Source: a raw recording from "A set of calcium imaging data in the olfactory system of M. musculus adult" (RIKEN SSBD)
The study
The authors use in vivo two-photon GCaMP imaging in the adult mouse olfactory system, from sensory neurons to mitral/tufted (M/T) cells, to compare activity during nasal airflow and during odors at several dilutions.

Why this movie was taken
It is one trial of a concentration series with amyl acetate, ethyl hexanoate and blank trials. A living, tracheotomized mouse receives amyl acetate 1:8100 (odor and dilution inferred from the file label) under artificial sniffing, one cycle per 0.6 s (inferred). GCaMP3 reports calcium in M/T cells, probably their dendrites in glomeruli (inferred). Both panels show the same 445 x 24 µm strip, 0.66 µm per pixel, enlarged 3x. Top: gray fluorescence, fixed contrast, lightly smoothed. Bottom: dF/F against the mean of 48-53 s, 4 µm blur: black no change, red +30%, yellow +80%, white +150% or more, blue -25%, cyan -50%. 206 frames, 0.107 s apart, each the mean of 3 scans, cover 48.0-69.9 s of a 73 s recording. Odor onset was not recorded; about 55 s is inferred from signal timing in sampled trials of the series. No motion or bleaching correction; detector offset not subtracted. Individual structures are not labelled.

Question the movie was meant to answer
Does M/T calcium fluorescence change around the time of this odor presentation, and if so where in the strip, in which direction, and with what time course?

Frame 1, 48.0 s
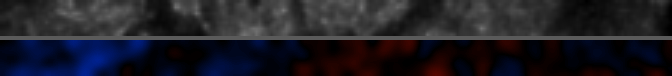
This strip crosses the surface of a living mouse's olfactory bulb, where mitral and tufted (M/T) cells probably carry the GCaMP3 signal in their apical dendrites. Each M/T cell normally sends one tuft into one glomerulus, where axons of sensory neurons sharing a single odorant receptor release glutamate onto it. Periglomerular and other local interneurons then shape that input, so M/T calcium can rise or fall. Because the trachea is bypassed, a pump draws air through the nose about every 0.6 s. Airflow alone can drive these cells, partly through mechanosensitive sensory neurons, and the trial asks what dilute amyl acetate adds to that rhythm.

The M/T cells are now in their pre-odor state, about 7 s before the inferred onset. Their fluorescence forms several mottled patches, probably glomerular neuropil, parted by dark gaps that may be vessels or unlabelled cells around glomeruli. Calcium is not uniform: the glomerulus at the left end sits roughly 10% below its own 48-53 s average, the central one is slightly below its own, and the central one's round neighbor to the right is slightly above. The left glomerulus may be caught in a trough between airflow-driven transients, since one frame samples only about a sixth of a sniff. Noise or slight movement could also contribute, so later frames must show whether this dip repeats.

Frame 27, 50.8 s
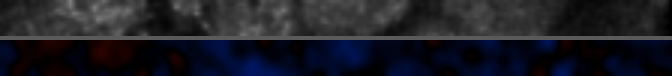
The M/T cells are fluctuating around a steady baseline before the odor, and the rhythm fits the artificial sniff. The left glomerulus answers the earlier question: its dip recurs. Its calcium is low at 48.0 s, above average by 49.0 s, low again at 49.8 s and near average now. The round glomerulus right of the central one does roughly the reverse, high at 48.0 and 49.8 s but low at 49.0 and 50.8 s. The rhythm repeats every 0.60 s: the left glomerulus peaks about 0.25 s after that round one, close to opposite phase, while the central glomerulus lags it by only about 0.07 s.

Airflow therefore probably drives different glomeruli at different phases. Sensory input may arrive with different latencies, or local interneurons may delay or suppress some tufts; calcium alone cannot separate these. Patch outlines stay put, which argues against large sideways movement. Pump-locked shifts in depth remain possible, although one simple movement should make patches swing together or exactly oppositely, without the intermediate lag of the central glomerulus. The swings of whole glomeruli stay within about 15%, the background against which any odor response must be judged.

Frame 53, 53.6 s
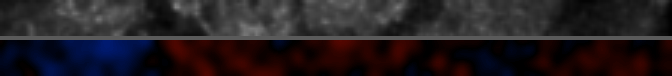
The M/T cells remain in their airflow-driven baseline, with no odor response yet. The left glomerulus falls below average at 51.2 and 52.2 s, rises modestly at 52.6 s, dips again at 52.9 s, recovers at 53.1 s and is low once more at 53.6 s, while the central patches largely do the reverse. On a 0.6 s cycle, these moments fit the phases found earlier, so this is the fast sniff rhythm rather than a slow swing. No patch builds up from cycle to cycle.

The opposition may reflect glomerulus-specific input latency or local inhibition. The central glomeruli also differ: at 52.2 s one is near baseline while its right-hand neighbor is still slightly high, as expected if the neighbor keeps its own sniff phase. The dim zone at the right end ripples weakly in time with the central glomerulus, so it may hold airflow-sensitive tufts of its own; out-of-focus neuropil signal or slight depth movement could also produce that. The same rhythm occurs in a blank trial of this series, so it belongs to airflow and the pump, not to odor. An odor effect should exceed or reshape it over several sniffs.

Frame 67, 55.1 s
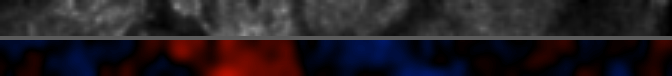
M/T tufts in one central glomerulus, just right of the dark gap, appear to begin a new calcium rise near the inferred odor onset. Until about 54.8 s the airflow rhythm continues, with the left glomerulus and the center trading highs and lows. At 54.5 s this central glomerulus is almost 10% below average; one 0.6 s cycle later it stands about 12% above, and a small patch bordering the dark gap rises equally. Because both moments share a sniff phase, airflow rhythm alone does not readily explain the change.

The rise stops sharply at the border with the round neighbor to its right, which is slightly below average. That favors glomerulus-specific input over a movement shared across the strip. Amyl acetate is probably reaching sensory neurons feeding the rising glomerulus, whose glutamate release depolarizes its M/T tufts. The neighbor's dip could reflect lateral inhibition, but it was as low at 53.8 s, so its ordinary trough suffices. A single small step is provisional: repeated or growing rises must confirm an odor response.

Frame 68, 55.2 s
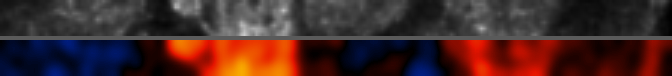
M/T tufts are now responding beyond their airflow rhythm, which strengthens the provisional reading of an odor response. In about 0.1 s the central glomerulus climbs from roughly +12% to +45%, about three times its largest earlier swings. The small bright patch bordering the dark gap rises equally, perhaps part of the same glomerulus or a separate one. A more distant glomerulus toward the right, at baseline a frame ago, reaches about +20%, and a narrow strip at the far right edge about +15%.

The glomerulus between the central and distant ones stays near or slightly below baseline, so the activation is patchy. That fits amyl acetate exciting sensory neurons with particular receptors, and argues against one movement brightening the whole strip. The later glomerulus may receive slower or weaker input; GCaMP3's own lag prevents a firm latency estimate. The left glomerulus dips, but within its pre-odor range, so inhibition is not established. Whether the rises persist between sniffs remains open.

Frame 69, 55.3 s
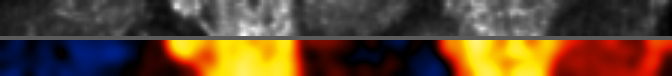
M/T tufts in two separate glomeruli are now strongly active, consistent with amyl acetate recruiting them within a single sniff. The central glomerulus and its small neighboring patch reach about +80%. The distant right-hand glomerulus jumps from about +20% to a similar level in roughly 0.1 s, and the narrow strip at the far right edge, perhaps the rim of a further glomerulus, reaches about +30%. That steep catch-up weakens my earlier suggestion of weaker input to the right-hand glomerulus; a slightly later start fits better, perhaps from later sensory neuron firing or slower local recruitment. In slice work, external tufted cells excited by sensory axons in turn excite mitral cells in a feedforward step (PMC6709216), which could help steepen such rises.

The glomerulus between them stays near baseline, so activation is not simply spreading sideways. The dim right end rises to about +20%. A similar rise begins there at this time in the blank trial of this series, without its bright neighbor, so it need not be odor or out-of-focus light: a change in airflow at the stimulus port, or a trace contaminant, could drive it. The left glomerulus remains modestly low, within its pre-odor range, so inhibition is still unproven.

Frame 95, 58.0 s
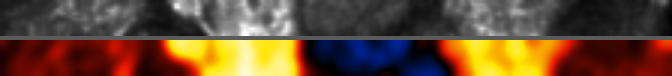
M/T tufts in the two activated glomeruli stay excited across several sniffs, confirming a response far beyond the airflow rhythm, most simply to amyl acetate; neither responds in the blank trial. Their time courses diverge. The central glomerulus and its small neighbor climb to about +150% or more by 55.6 s, hold that until about 56.8 s with little ripple, then ease to near +100% at 58.0 s. The right-hand glomerulus pulses with every sniff from the start: it peaks near +145-150% at 55.9 and 56.4 s, its later peaks shrink to about +130% by 57.6 s, and between them it falls to +70-100%. Its sensory drive probably arrives in discrete pulses, while the central tufts stay excited or near indicator saturation between sniffs. Receptor adaptation or feedback inhibition could explain both declines. The strip at the far right edge is briefer, near +70% at 55.7 s and about +20% now.

The glomerulus between the active pair loses most of its airflow ripple as its calcium sinks to roughly -10 to -15%. The blank trial keeps that ripple, so the pump rhythm alone has not changed; odor-evoked lateral inhibition is a likely cause, with reduced sensory drive the alternative. The left glomerulus is not inhibited: it reaches almost +30% at 56.2 s, and its troughs now sit slightly above baseline. The dim right end pulses to about +30%, but it does nearly the same in the blank.

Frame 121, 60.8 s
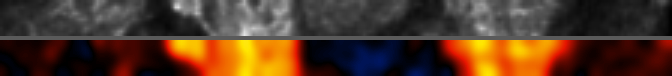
M/T tufts in both activated glomeruli are now losing calcium while still following the sniff. At a matching sniff phase, the central glomerulus falls from about +100% at 58.0 s to +60% at 60.4 s, and the right-hand one from about +75% to +40%. The right-hand glomerulus keeps the stronger rhythm: it still surges to almost +100% at 59.4 s and +85% at 60.6 s while the central one ripples only weakly, so its sensory drive probably still arrives in pulses. Receptor adaptation or feedback inhibition could explain the decline; because the pulses continue, a complete end of odor does not.

The glomerulus between them stays about 5-15% below baseline, with its airflow ripple still reduced to less than half its pre-odor size, and is no shallower at 60.4 s than at 58.0 s. The blank trial keeps a full ripple around baseline through these seconds, so this suppression belongs to the odor. It does not fade as its neighbors decline, which suggests sustained lateral inhibition or reduced sensory drive rather than a moment-by-moment copy of their activity. The left glomerulus dips slightly below baseline again at 58.8-59.4 s, so its earlier elevation was brief. The dim right end weakens to small pulses; because it also pulses in the blank, its own airflow-linked input explains it better than light from its bright neighbor.

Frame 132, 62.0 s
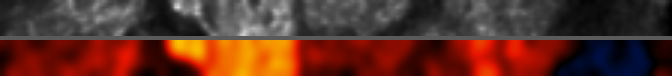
The whole strip changes state within about one sniff near 61.4 s, probably because amyl acetate delivery stops and the nose returns to plain airflow. M/T tufts in the right-hand glomerulus give a last pulse to about +70% at 61.1-61.2 s; the next fails, and they slide to +25% by 62.0 s. The central glomerulus instead swings more strongly with each sniff, from about +40% to +70%, so its tufts remain excited while airflow modulates them again.

The glomerulus between them escapes from suppression: it is about 10% low at 61.6 s, apart from a near-baseline moment at 61.2 s, then rises to +20% at 61.9 s as its full rhythm returns. This overshoots its pre-odor peaks of about +8% and also occurs after two other odor trials but hardly in the blank, which favors release from odor-evoked inhibition, with rebound, over movement.

The left glomerulus rises to about +20% and the dim right end sinks to 5-8% below baseline. Both steps, up on the left and down on the right, also occur in the blank at this moment, so they probably report the switch in airflow at the stimulus port rather than odor. The end time is inferred from these shared changes, since stimulus times were not recorded.

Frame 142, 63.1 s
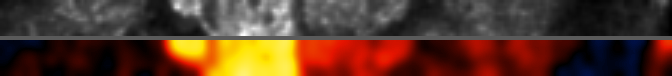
M/T tufts in the central glomerulus keep a raised calcium level with a strong sniff rhythm, while those in the right-hand glomerulus continue to decline. The central one falls to about +40-45% between sniffs but returns to +80% at 62.5 s and slightly more at 63.0-63.1 s, so its response has stopped fading for now. Its swings are a larger share of its fluorescence than before odor, as if airflow-driven input now acts on tufts that are already excited. The right-hand glomerulus slides from roughly +25% to +15% with little surge, as expected if its odor-driven pulses have stopped and residual calcium is clearing. Lingering odor acting on more sensitive central receptors could explain the difference, as could sustained firing there.

The glomerulus between them now pulses nearly in step with the central one, reaching about +20% and then almost +30% and dropping to about +3-5% between. Recovery beside a still-active central glomerulus argues against inhibition driven simply by that neighbor. A post-inhibitory rebound fits the raised peaks and troughs better than restored airflow drive alone, because both exceed their pre-odor levels. The left glomerulus again swings oppositely, but its peaks reach about +20%, above its pre-odor range; a similar upward step follows the blank, so this need not be odor.

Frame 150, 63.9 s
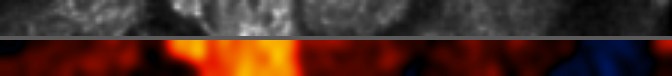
M/T tufts in the central glomerulus keep a raised calcium plateau with a sniff-timed ripple: the signal falls from about +85% to +45% by 63.4 s, returns to roughly +85% at 63.6 s and is near +55% at 63.9 s. The repeated peak argues for little net decay. The glomerulus just to its right pulses in step, from almost +30% to +5% and back, while the left one does roughly the reverse, between about +20% and baseline.

In total fluorescence, the central trough is a drop of about one-fifth, roughly twice the relative swing before odor. The middle glomerulus's texture sharpens as it brightens, which slight pump-locked depth movement could produce, but so could tufts brightening against a steadier background. Movement is unlikely to be the main cause: the pump never stopped, yet this glomerulus lost most of its ripple while odor was acting and has now regained it. Airflow-driven input, gated by the local circuit, explains that better.

The right-hand glomerulus lingers near +10-15% without a clear pulse. The dim right end stays about 5-10% low throughout the cycle. It is slightly low at this time in the blank too, so after-effects of the airflow switch or slow drift are more likely than odor-evoked suppression.

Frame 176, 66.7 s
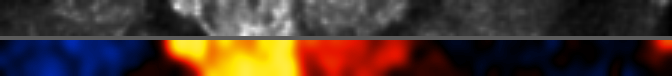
M/T tufts in the right-hand glomerulus finish their response and return to baseline, while those in the central one hold a plateau about 12 s after the inferred onset. At one sniff phase, the right-hand glomerulus goes from about +8% at 64.3 s to just below baseline at 66.7 s, with little pulse; it is essentially at baseline from about 65.5 s. The central one peaks near +80-85% at 64.2, 64.9 and 66.7 s and falls to about +45% between sniffs. More sensitive receptors feeding it, lingering odor or sustained M/T firing could explain that persistence; the blank trial shows no such plateau.

The glomerulus between them repeatedly reaches +25-30% and stays about +3-8% between peaks. Because its whole cycle sits above the pre-odor range, restored airflow drive alone does not suffice. Rebound or delayed excitation is the better reading. Slow focus drift is less likely, since the elevation arrived within one sniff and the blank shows only a small rise of a few percent. The left glomerulus is back to about its pre-odor swing, with slightly deeper troughs. The dim right end recovers nearly to baseline at its sniff peaks, which argues against bleaching there.

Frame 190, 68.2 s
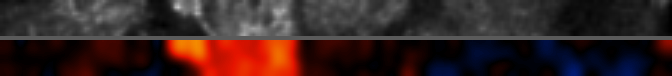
M/T tufts in the central glomerulus still hold raised calcium about 13 s after the inferred onset, and most of the apparent fall since 66.7 s is sniff phase. The central signal drops from about +80% to +35% by 68.2 s, while successive sniff peaks slip only from about +80% to just over +70%. The troughs slip too, from +45% at 63.4 s to +35% now, so the plateau is decaying slowly, as lingering odor clears or sustained firing wanes.

The glomerulus to its right still peaks near +25% on each sniff and falls to about +3% between them; the left one rises as they fall. In total fluorescence, both troughs are drops of roughly one-fifth. The middle glomerulus's texture still sharpens as it brightens, so slight depth movement may add to the ripple. The steady recurrence of this rhythm since odor delivery apparently ended, after its near loss during the odor, still points mainly to airflow-driven activity.

The right-hand glomerulus stays near baseline, its response over. The dim right end ripples between baseline and about -8%, so the recovery at 66.7 s was partly sniff phase.

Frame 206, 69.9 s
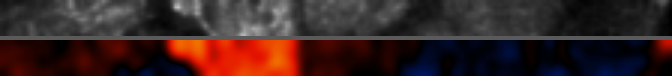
M/T tufts in the central glomerulus still hold raised calcium about 15 s after the inferred onset, and are slowly easing. Averaged over each sniff, the signal has gone from about +65% near 65 s to +50% now, with peaks slipping from about +70% at 68.5 s to just under +60% at 69.7 s. A blank trial also sags by about 5% at the end, so part of this may be drift rather than falling calcium.

The glomerulus to its right still pulses in step, from just over +20% to near baseline, with a weaker last peak of about +18%; its rebound-like elevation is fading as well. The left one keeps moving roughly oppositely within its pre-odor range. The right-hand glomerulus stays slightly below baseline.

Overall, amyl acetate most simply explains two strong, localized rises: one outlasting this window, the other essentially over about 10 s after onset. It also explains the lowered, flattened calcium of the glomerulus between them and that glomerulus's overshoot afterward, neither of which the blank reproduces. Inhibition is the likely cause, but calcium in M/T tufts cannot exclude reduced sensory input. Lingering odor and sustained M/T firing cannot be separated here.

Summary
Sensory neurons that share an odorant receptor converge on one glomerulus, where their glutamate excites mitral/tufted (M/T) tufts and local interneurons shape the result. From 48 to about 54.9 s, the tufts showed only a sniff-timed ripple of 0.6 s within about ±15%, with the left glomerulus peaking about 0.2-0.25 s after the central ones. The central glomerulus rose at 55.1 s, and the right-hand one followed about 0.1 s later. The central response held at or above about +150% from 55.6 to 56.8 s, while the right-hand one pulsed with each sniff, peaking near +145-150% at 55.9 and 56.4 s. Both then declined. The glomerulus between them sank to about -10 to -15% and lost most of its ripple. Near 61.4 s, probably when odor delivery stopped, the right-hand pulses ended, falling to +25% by 62.0 s and baseline by about 65.5 s. The middle glomerulus recovered its rhythm and overshot to +20-30%, and the central one kept a slowly decaying plateau, still swinging between about +30 and +70% in the last 1.5 s.

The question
Yes: M/T fluorescence rises strongly around the inferred odor time, in two glomerulus-like patches, a small patch beside the central one and, more briefly, a strip at the far right edge. The 55.1-55.3 s frames show the onset, 60.8 s shows both main responses, and 63.9 and 69.9 s show the central one outlasting the other. A blank trial of the series lacks the two main rises, and an amyl acetate 1:2700 trial repeats them. The glomerulus between the active pair falls by about 5-15%, flattens and then overshoots; the blank does not reproduce this, so it is odor-linked, though inhibition is not proven to be the mechanism. The left glomerulus shows only brief rises. The dim right end pulses to about +30%, but it does so in the blank too, so that change is not specific to odor. The answer is clear for place, direction and time course, and partial for cause: odor onset and offset were not recorded, and amplitudes are approximate because detector offset remains and the display stops at +150%.

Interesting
1. The two responses last very differently: one is over about 10 s after onset, the other persists at 15 s. More sensitive receptors detecting lingering odor, or sustained M/T firing, could explain this. The difference is clear, its cause unknown. Recording odor concentration at the nose, imaging sensory axons and M/T tufts together, and repeating across dilutions would help.

2. The glomerulus between the active pair dips, loses its airflow rhythm, then overshoots within one sniff when the right-hand pulses stop. Another amyl acetate trial and an ethyl hexanoate trial show the same sequence, and the blank keeps the rhythm near baseline. Odor-evoked lateral inhibition followed by rebound is a good guess, but reduced sensory drive is possible. Confidence is high that it is odor-linked, moderate for inhibition. Imaging sensory axons there and local GABA-receptor block could test it.

3. Glomeruli ripple at different sniff phases before odor, with lags between 0.07 and 0.25 s. Simple depth movement fits poorly, because lags are graded and the ripple fades in one glomerulus during odor while the pump runs on. Airflow latencies or local inhibition are more likely, though a small movement component remains possible. The dim right end's response in the blank likewise suggests sensitivity to airflow at the stimulus port, or a trace contaminant. Imaging with a calcium-independent marker while changing or stopping the airflow would separate these.

